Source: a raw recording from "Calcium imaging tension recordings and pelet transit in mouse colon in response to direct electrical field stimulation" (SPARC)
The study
The authors stimulate excised mouse colon electrically and examine motility using tension recordings, pellet transit and calcium imaging of cholinergic neurons, nitrergic neurons and interstitial cells of Cajal. The colon was flushed of contents and perfused with oxygenated Krebs-Ringer solution at 35 degrees.

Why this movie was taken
It is one of many recordings in the collection, not chosen for what it shows, and may be uneventful. It is a single widefield view of the middle colon, with GCaMP6f in cholinergic (ChAT) myenteric neurons; grey is GCaMP, brighter when calcium rises. The proximal colon, not the imaged region, is stimulated at 20 Hz for 10 s. The file name gives no clear stimulus onset, so it is unknown. The 479 frames are each the mean of 5 original frames, about 0.3 s apart, covering 0 to about 143 s if 0.06 in the file name means seconds per original frame. Averaging blurs faster events. The scale is uncertain. Contrast is fixed for the whole movie (gamma 0.8); movement and bleaching are uncorrected, so tissue shifts or focus changes can alter brightness.

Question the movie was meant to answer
Does calcium in cholinergic myenteric neurons of the middle colon change around proximal stimulation, and if so where and when, and does the tissue move?

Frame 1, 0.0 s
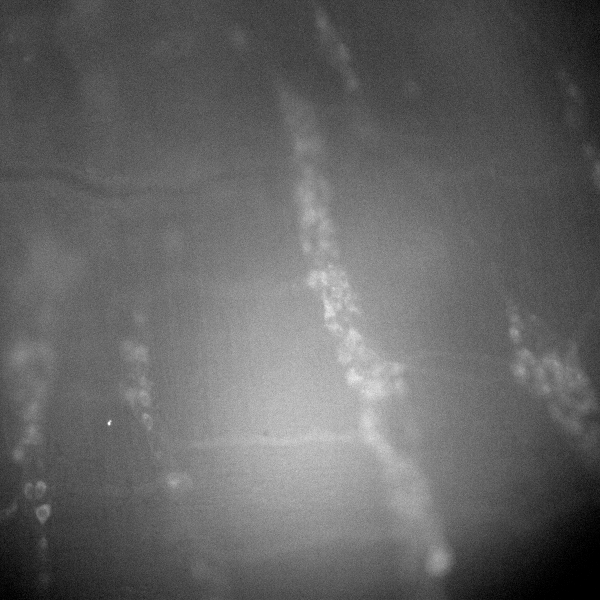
The myenteric plexus lies between the colon's longitudinal and circular muscle layers, and here its cholinergic neurons carry GCaMP6f. They crowd into several elongated ganglia, the longest running through the middle of the field, and a thin internodal strand leaves that ganglion sideways, probably carrying axons toward its neighbour. In mouse colon, ganglia usually lie along the circular muscle, so the long axis here is probably circumferential, though the frame does not prove it.

From other work, cholinergic neurons include excitatory motor neurons that contract muscle through acetylcholine, as well as interneurons and sensory neurons that relay signals along the gut. Stimulating the proximal colon therefore asks whether activity travels down these pathways to neurons that receive no direct stimulus. Spikes would open calcium channels and brighten GCaMP; muscle contraction would drag the ganglia.

At present the neurons show resolvable somata at uneven resting brightness. A few at the lower left form rings around dark centres, as expected when GCaMP stays out of the nucleus, which argues against heavily overloaded, nucleus-filled cells there. Other ganglion stretches are blurred because the tissue is not flat, so their dimness need not mean low calcium. One frame cannot separate resting from active neurons; it only sets the baseline.

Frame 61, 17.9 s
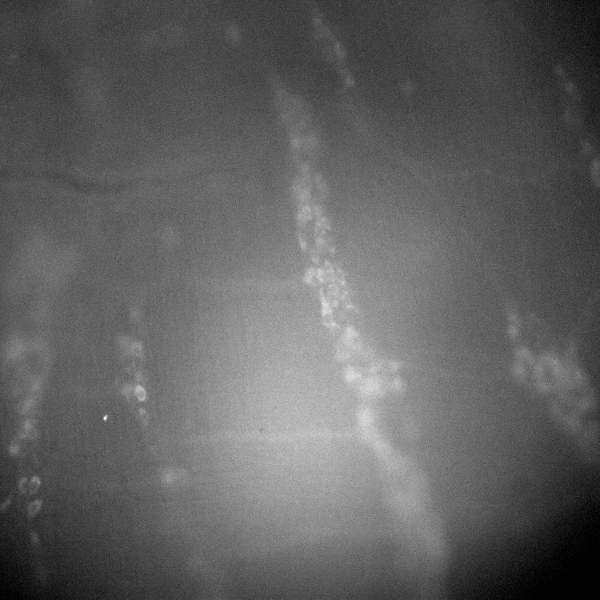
Single cholinergic neurons are firing at different times, with no sign yet of a ganglion-wide response. In the long ganglion, a ring-shaped soma flashes near 3.3 s and another stays bright from about 4.5 to 7 s, then flickers again near 16 s. The tissue is displaced then, but neighbouring somata keep their brightness, so spikes letting calcium in fit better than focus. In the touching pair at the lower left, one cell brightens strongly by 9 s, stays slightly raised at 12 s and matches its partner again by 15 s. A soma just above the long ganglion's lower bulge is bright from about 13 to 17 s, and by 17.9 s a ring-shaped neuron in the small neighbouring ganglion brightens.

The whole plexus slid diagonally, furthest at about 6 s, then returned lengthwise by 12 s and sideways by about 16 s. Its ganglia kept nearly the same spacing, so muscle contracting elsewhere probably dragged this region. Scattered firing may be ongoing activity or responses to that stretch; without a stimulus time, neither can be tied to stimulation.

The bright end of the long ganglion at 0 s faded within 2 s and did not return with the tissue, so that baseline probably included an active cell.

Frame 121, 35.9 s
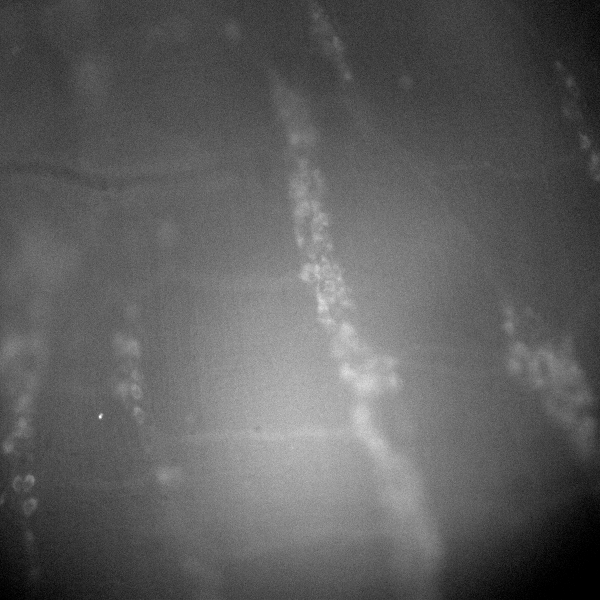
Cholinergic neurons keep firing one at a time, now in at least four ganglia, and no wave or shared rise crosses the plexus. The ring-shaped neuron in the small ganglion stays bright at 20.9 s and has faded by 23.9 s. At 20.9 s a blurred, out-of-focus soma lights up near the lower end of the long ganglion. A cell on the near edge of the right-hand ganglion follows at about 23 s, a soma in the upper half of the long ganglion at 26.9 s and a different one just below it at 30 s. A neuron in the left-hand ganglion flashes near 27 s. Some cells repeat: one at the upper tip of the right-hand ganglion fires near 20 s and again near 32 s. Most flashes last 1-3 s, as expected for short spike bursts followed by calcium clearance.

Because the active sites jump between ganglia, a signal passing down one pathway looks unlikely; ongoing synaptic or intrinsic firing is more plausible. Most cholinergic neurons in quiet mouse middle colon are sporadically or constantly active in this uncorrelated way (PMC11937701). The tissue drifts only slightly while neighbouring cells stay unchanged, so movement explains these flashes poorly. Nothing here clearly marks the stimulus.

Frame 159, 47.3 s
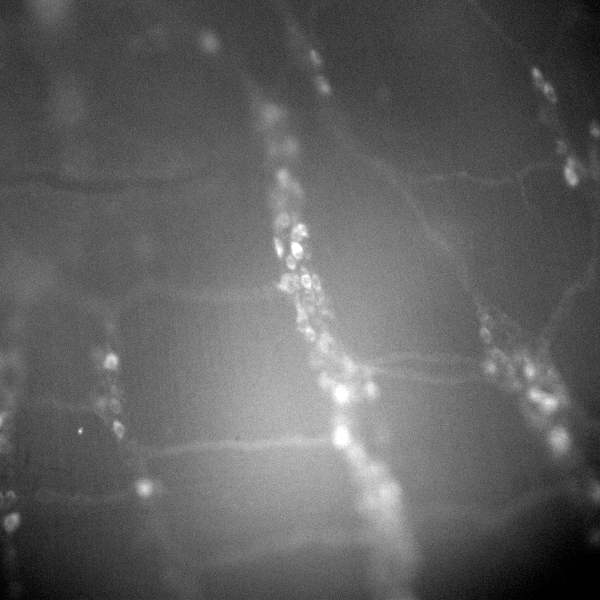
Cholinergic neurons across the whole plexus now switch from scattered firing to a shared response. From about 37 s, and mostly between 37.7 and 39.8 s, somata brighten in every ganglion and the internodal strands light up, including ones barely visible before. The tissue hardly moves and the background between ganglia rises only a few percent, so a calcium rise explains this better than a focus shift. The bright strands suggest axons are carrying spikes between ganglia. The right-hand and long ganglia tend to rise up to about a second before the left-hand ones, but cells within a ganglion differ as much, so no travelling wave is resolved.

The strands dim after 39.8 s but stay above rest, while activity in somata shifts between cells. Two near the long ganglion's lower bulge stay bright, those in its middle stand out from 43.4 s, and deeper cells of the right-hand ganglion brighten by 47.3 s. Sustained synaptic drive is probable.

The plexus slides mainly after 43.4 s, so firing precedes movement. In four other recordings from the same experiments, three of cholinergic and one of nitrergic neurons, a shared rise also starts at 36-38 s, too regular for spontaneous motor complexes. Middle-colon neurons answer proximal stimulation within about a second (PMC11937701), so a stimulus beginning near 36-37 s is the likely cause, although no marker shows it.

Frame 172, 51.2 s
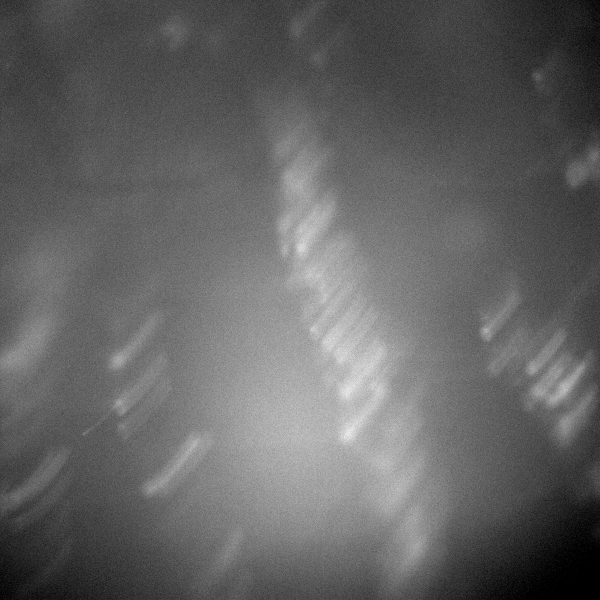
A second group of cholinergic neurons reaches its strongest activity just before the muscle abruptly moves. Of the somata that can be followed, just over half are brighter by 50.9 s than they were at the peak near 40 s, chiefly in the right-hand ganglion and in and below the small left ganglion, while many cells that led the first rise have dimmed. A ring-shaped neuron at the upper end of the right-hand ganglion brightens from 48.5 s and stays bright, rounder somata deeper in that ganglion strengthen alongside it, and a cell in the small left ganglion joins by 50.0 s. Outlines sharpen a little too, but different cells follow different courses in nearly still tissue, so a shift of spiking to other cells fits better than refocusing.

Between 50.9 and 51.2 s the whole plexus jerks, smearing each soma into a diagonal streak that starts at its former position. Streaks are longest on the left, so the wall may be deforming as well as sliding. Smearing hides calcium here.

The movement comes about 14 s after shared firing began. In other colons, proximal stimulation moves the middle colon on average 10 s after stimulus onset, often just as the train ends, with many cholinergic neurons firing beforehand (PMC11937701). The delay therefore need not mean that these neurons drove muscle directly; many may be interneurons, or inhibition may have held the muscle back.

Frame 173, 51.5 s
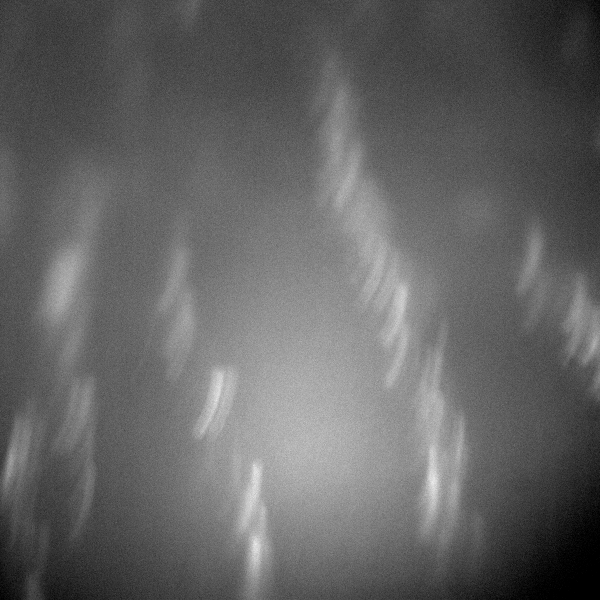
The muscle is still carrying the plexus at speed, and its pull is changing direction. Each soma's streak begins where the last one ended and curves from diagonal to nearly parallel with the long ganglion, covering several soma widths in 0.3 s. If that ganglion lies circumferentially, as I guessed, circular muscle is probably adding to or replacing an initial lengthwise pull. Neighbouring wall swinging or rotating the tissue could also bend the path.

Streaks on the left and right are now similar in length and the ganglia draw little closer, so most of the plexus is being carried as a unit. This weakens my earlier suggestion of local longitudinal shortening.

Neurons at the long ganglion's formerly blurred lower end form sharp, bright streaks, while its upper end stays soft. The wall has probably tilted or shifted in depth, so their new brightness is not evidence of firing. Calcium stays unreadable until the tissue slows.

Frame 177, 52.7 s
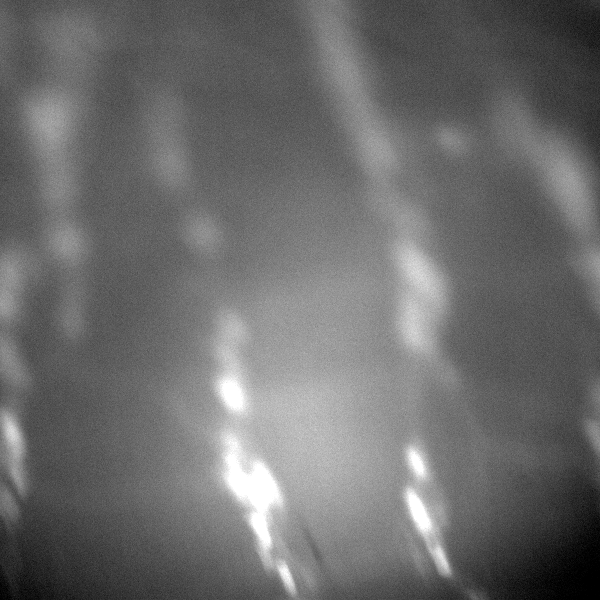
The muscle's pull is weakening but not letting go: the plexus keeps travelling along the long ganglion's axis, each step shorter than the last, and has not begun to return. Probably contracting muscle is approaching balance with the stretched wall. The ganglia keep nearly the same spacing, so this patch is still mainly carried as a unit.

The haul brings in neurons that lay beyond the field, and several are dazzlingly bright by 52.7 s. A neuron below the touching pair, already visible as a streak at 51.5 s, also becomes very bright by 52.1 s. Slowing concentrates its light and focus is changing, but sustained firing with high calcium probably contributes; for the newcomers there is no baseline.

Meanwhile the touching pair and most of the long ganglion blur as sharp focus passes to the incoming cells, so the wall is still tilting or bending in depth. The blurred neurons' dimming is therefore not evidence that they have stopped firing.

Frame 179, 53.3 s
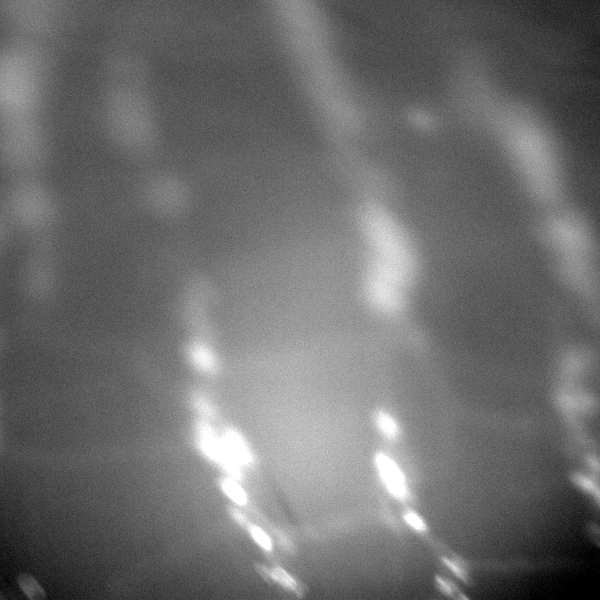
The muscle is still hauling the plexus without relaxing, but the pull is easing unevenly. Each soma moves a shorter step after 53.0 s than before it. The shortening is along the ganglia, while the crosswise drift persists and perhaps grows slightly, so the path swings back toward a diagonal. If the ganglia lie circumferentially, circular muscle's pull is probably reaching its limit while a lengthwise pull continues, though distant muscle dragging or twisting the wall could also do this. The ganglia keep nearly the same spacing, which argues against strong local shortening.

The brightest neurons in the two central ganglia stay bright as smearing shrinks, so the slowdown alone did not create their light; sustained high calcium is plausible, as is strong GCaMP expression. More somata enter from below, and those at the edge are dimmer despite crisp outlines. Activity may therefore differ between cells, but illumination also falls off there. The uppermost bright soma softens and dims as it leaves focus, so its calcium need not have fallen.

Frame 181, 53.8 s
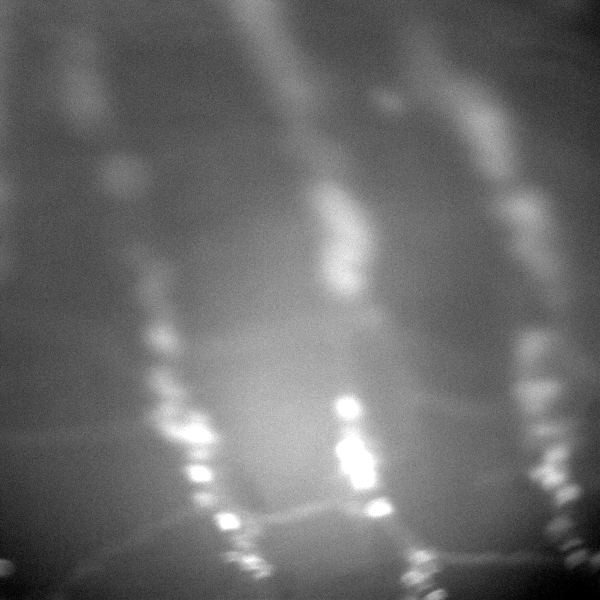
The muscle stops hauling the plexus along the long ganglion's axis but keeps dragging it sideways. By 53.6-53.8 s the lengthwise shift has almost vanished, while the crosswise step is at least as large as before, so overall speed has hardly fallen. This supports two separable pulls, with the first probably balanced by the stretched wall. If the ganglia lie circumferentially, the remaining pull runs along the gut and could be longitudinal muscle. The ganglia keep their spacing, so that shortening is probably elsewhere.

The sideways shift brings more of the right-hand ganglion into view as a chain of somata. In the central ganglion the brightest cells remain saturated, compatible with sustained high calcium, whereas the bright cluster in the ganglion to its left dims. Calcium clearance there is possible, but the soma just above also softens, so focus may explain it. The internodal strand between these ganglia sharpens, probably because motion now runs along it; axonal firing need not have increased.

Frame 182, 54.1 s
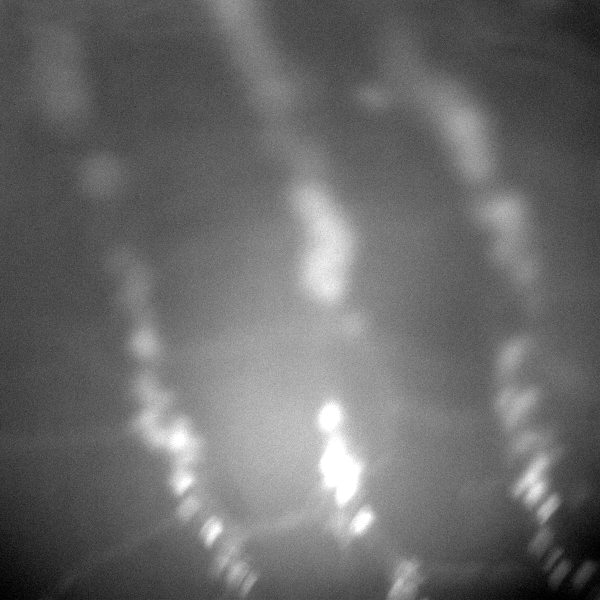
The wall has begun to give back its lengthwise displacement while the sideways drag continues. Somata at the lower ends of the ganglia reverse course and streak diagonally back, whereas those near the upper ends still move almost purely sideways. The sideways step has barely weakened, so the two pulls still behave separately. The lengthwise one probably passed its balance point, letting the stretched wall recoil; if the ganglia lie circumferentially, circular muscle may be starting to relax.

Because lower somata retreat and upper ones do not, each ganglion lengthens by a few percent, so this patch is no longer carried purely as a unit. Local relaxation could stretch it, but tilting of the wall could mimic this.

The central neurons stay saturated, so their calcium cannot be followed. The strand joining the two bright ganglia blurs again now that motion crosses it, supporting the view that its earlier sharpening was not axonal firing.

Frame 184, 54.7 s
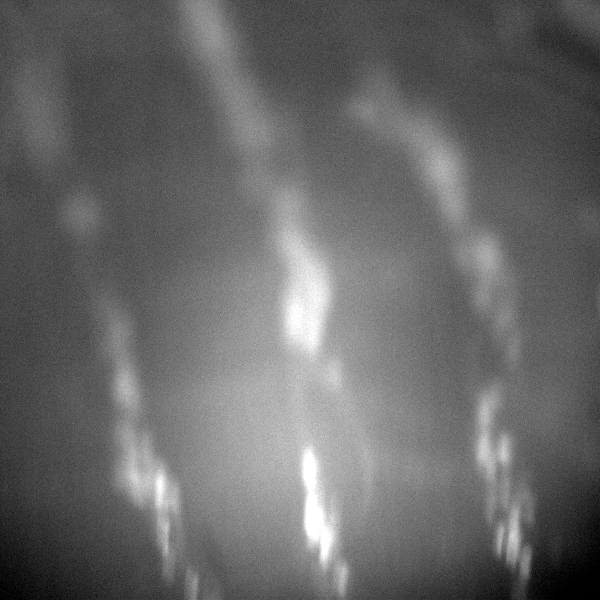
The whole patch of wall is now giving back its lengthwise displacement, and the sideways pull is fading. Somata near the upper ends, which had moved almost purely sideways, join the retreat. Each soma's lengthwise step grows from 54.4 to 54.7 s while its crosswise step shrinks, so streaks swing toward the ganglion axis. A sudden release would usually recoil fastest at first, so this acceleration suggests that the opposing muscle is relaxing progressively, perhaps with inhibitory input, or that muscle elsewhere is pulling the wall back. The ganglia keep nearly the same spacing, although the right-hand ganglion's upper end lags, so slight local stretch or tilt continues there.

The brightest neurons remain saturated as they near the field's edge, so their calcium is still unreadable. The blurred cluster above them gains a brighter core, but its focus and illumination are changing, so firing is unproven. Faint lengthwise strands emerge as the crosswise strand disappears; motion blur explains this better than axonal activity.

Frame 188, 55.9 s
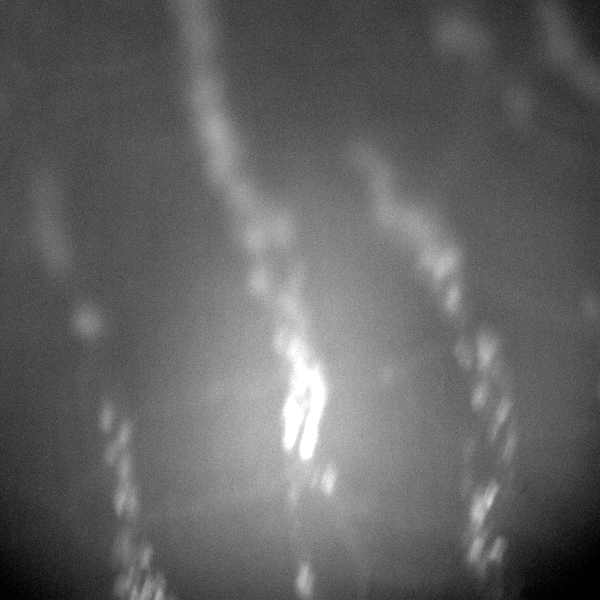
The wall keeps giving back its lengthwise displacement, but the return no longer accelerates: each soma's step stays nearly constant and shortens slightly in the central ganglion by 55.9 s. Relaxing muscle has probably settled into balance with tissue drag, though muscle elsewhere could be pulling steadily. The crosswise movement has not simply faded; it swings briefly toward the right-hand ganglion, then reverses by 55.9 s.

Somata in the left and central ganglia travel farther than those in the right-hand ganglion, and cells beyond its upper end move least, so the patch is shearing or stretching as well as sliding. Tilt could add to this.

As the wall's bending unwinds, focus returns to many somata. The central ganglion's blurred cluster resolves into separate, saturated neurons that outshine equally sharp neighbours. That makes high calcium plausible, although strong GCaMP expression and brighter central illumination remain alternatives. Faint internodal strands reappear, probably through refocusing rather than axonal firing.

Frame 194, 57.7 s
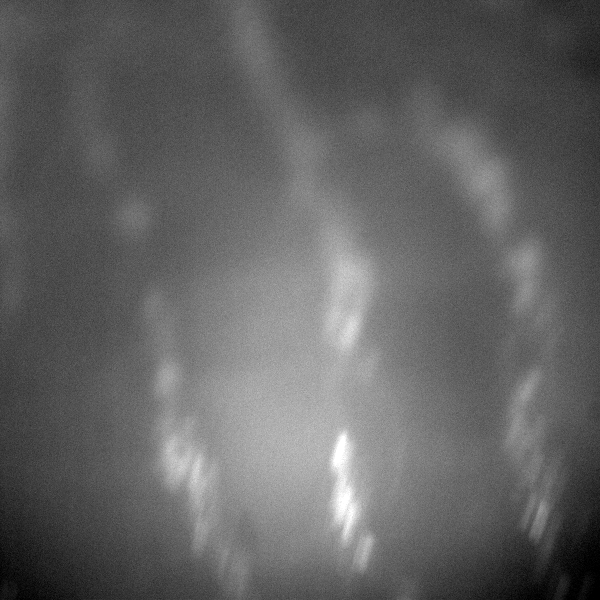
The colon wall stops relaxing, rests for a fraction of a second, and is hauled again. The return ends by 56.2-56.5 s, when the plexus barely moves; from 56.8 s every ganglion travels along its axis in the first haul's direction, at nearly steady speed through 57.7 s. Sideways, however, it now drifts toward the right-hand ganglion, opposite to the first haul. The muscle probably began a second contraction about 5 s after the first, with a different balance of lengthwise and circular pull; an active muscle elsewhere could drag this patch similarly. Repeated pulls fit rhythmic contraction, but two cycles do not prove it.

At the brief standstill, the central neurons remain saturated, so smearing cannot explain their light; high calcium or strong GCaMP expression remains possible. Internodal strands sharpen then and vanish once motion resumes, so they report focus and stillness rather than axonal firing. The cluster then blurs and dims as brighter neurons enter below it, as in the first haul, pointing to tilt rather than calcium clearance.

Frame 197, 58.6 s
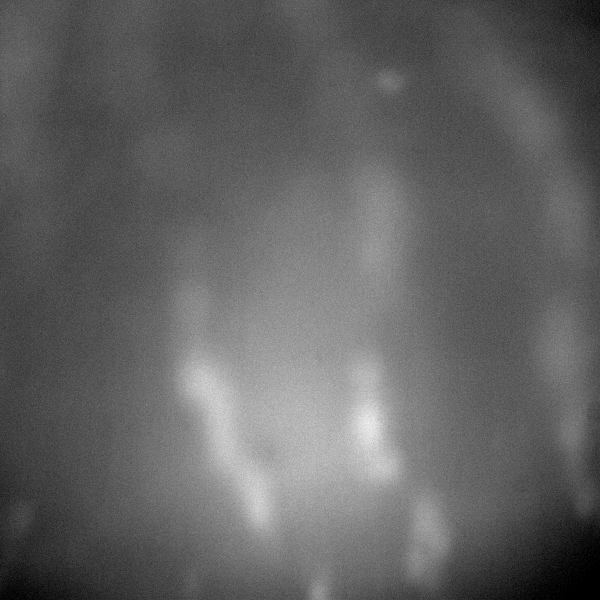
The muscle keeps pulling the plexus along its ganglia, and the wall now also moves bodily in depth. Lengthwise steps shorten after 58.0 s but persist through 58.6 s, so this second pull has not reached balance. The sideways drift dwindles in the central ganglion yet persists in the right-hand one, which draws slightly away while travelling less far lengthwise. This patch is therefore probably stretching or turning a little, although tilt could contribute.

From 58.3 s, somata in every major ganglion melt into smooth bands, including those newly arriving below the central ganglion. Tilt alone should bring some of them into focus, so the wall has probably lifted, sunk or thickened as muscle shortened. A small rounded spot between the upper ganglia sharpens meanwhile, as expected of something at another depth, so it need not be a firing neuron.

The brightest central neurons dim by 58.6 s while spreading out, which defocus explains without calcium clearance; the neurons' activity remains unreadable.

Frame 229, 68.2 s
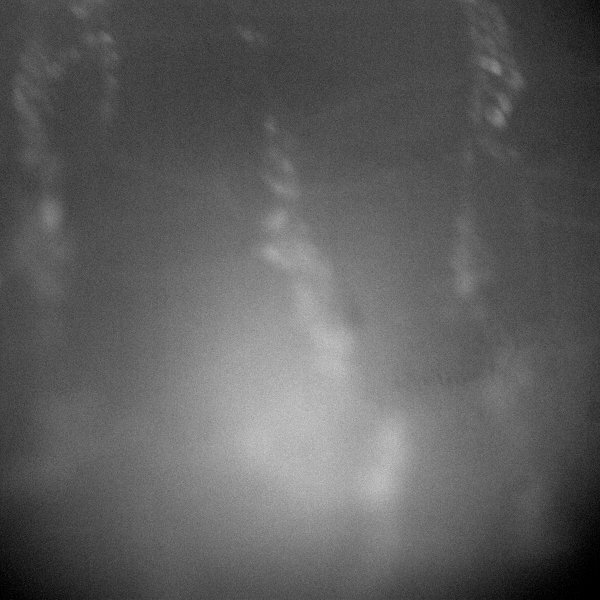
The second contraction outlasts the first: muscle keeps hauling the plexus lengthwise until about 64.0 s, some 7 s after it began, generally covering less distance as it goes. It carries the wall nearly twice as far from its resting place as the first haul did. By 64.9 s the ganglia have slipped partly back and sideways. They are drawn slightly in the haul's direction again until about 66.7 s, then return by 68.2 s, when diagonal smears mark renewed movement. The wall is probably relaxing in stages, perhaps because muscle tone holds it midway, though distant muscle could also be moving it.

The depth excursion was brief, because somata begin to sharpen by 60.1 s and are crisp by 61 s. Thereafter the upper ganglia resolve while lower ones stay soft, so the wall remains tilted.

Central neurons that were dazzling at 60.1 s are clearly dimmer by 63.4 s, when nearby somata show dark nuclei surrounded by modest GCaMP. Calcium may have fallen as shared firing subsided, but these cells also left the brightest illumination and sharp focus. No new plexus-wide rise accompanies the return, so recoil alone does not evidently trigger another burst.

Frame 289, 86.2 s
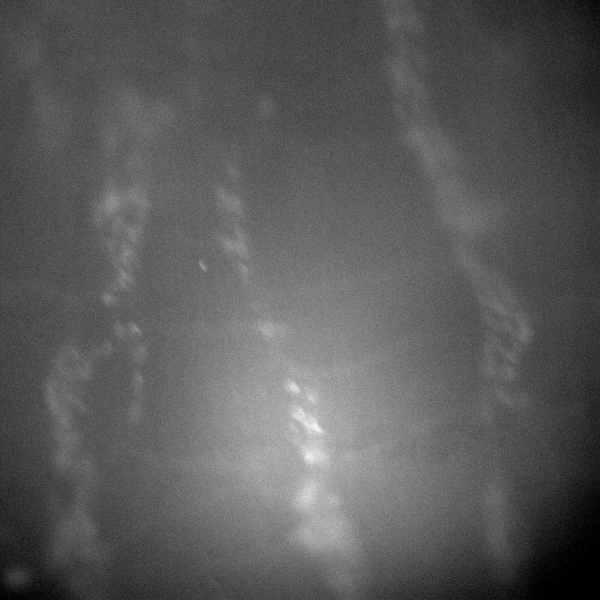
The muscle now releases most of its hold, and the wall gives back a lengthwise distance of about half the field, in unequal steps. The plexus first creeps slightly back in the haul's direction by 71.2 s, then returns quickly by 74.2 s, slows until 80.2 s and moves fast again to about 83 s. It is then drawn back in the haul's direction by several soma widths for about a second, before its quickest return, which diagonally smeared somata show is still under way at 86.2 s. Release is therefore interrupted by brief renewed pulls, perhaps phasic contractions on a falling tone. The ganglia keep nearly the same spacing, so this patch is mainly being carried; the muscle could lie elsewhere. Waning excitation or nitrergic inhibition could release it, but neither is visible here.

From about 81 s the lower left and central somata regain focus while the right-hand ganglion blurs, so the wall also untilts.

Central neurons that looked modest at 71.2 s brighten by 86.2 s as they enter the brightest illumination in better focus, so this need not be calcium. Their contrast is still less than half that of neurons occupying the same illumination during the first haul, when light was smeared and blurred. That supports raised calcium during the haul, although the cells may not be identical. No plexus-wide rise is evident.

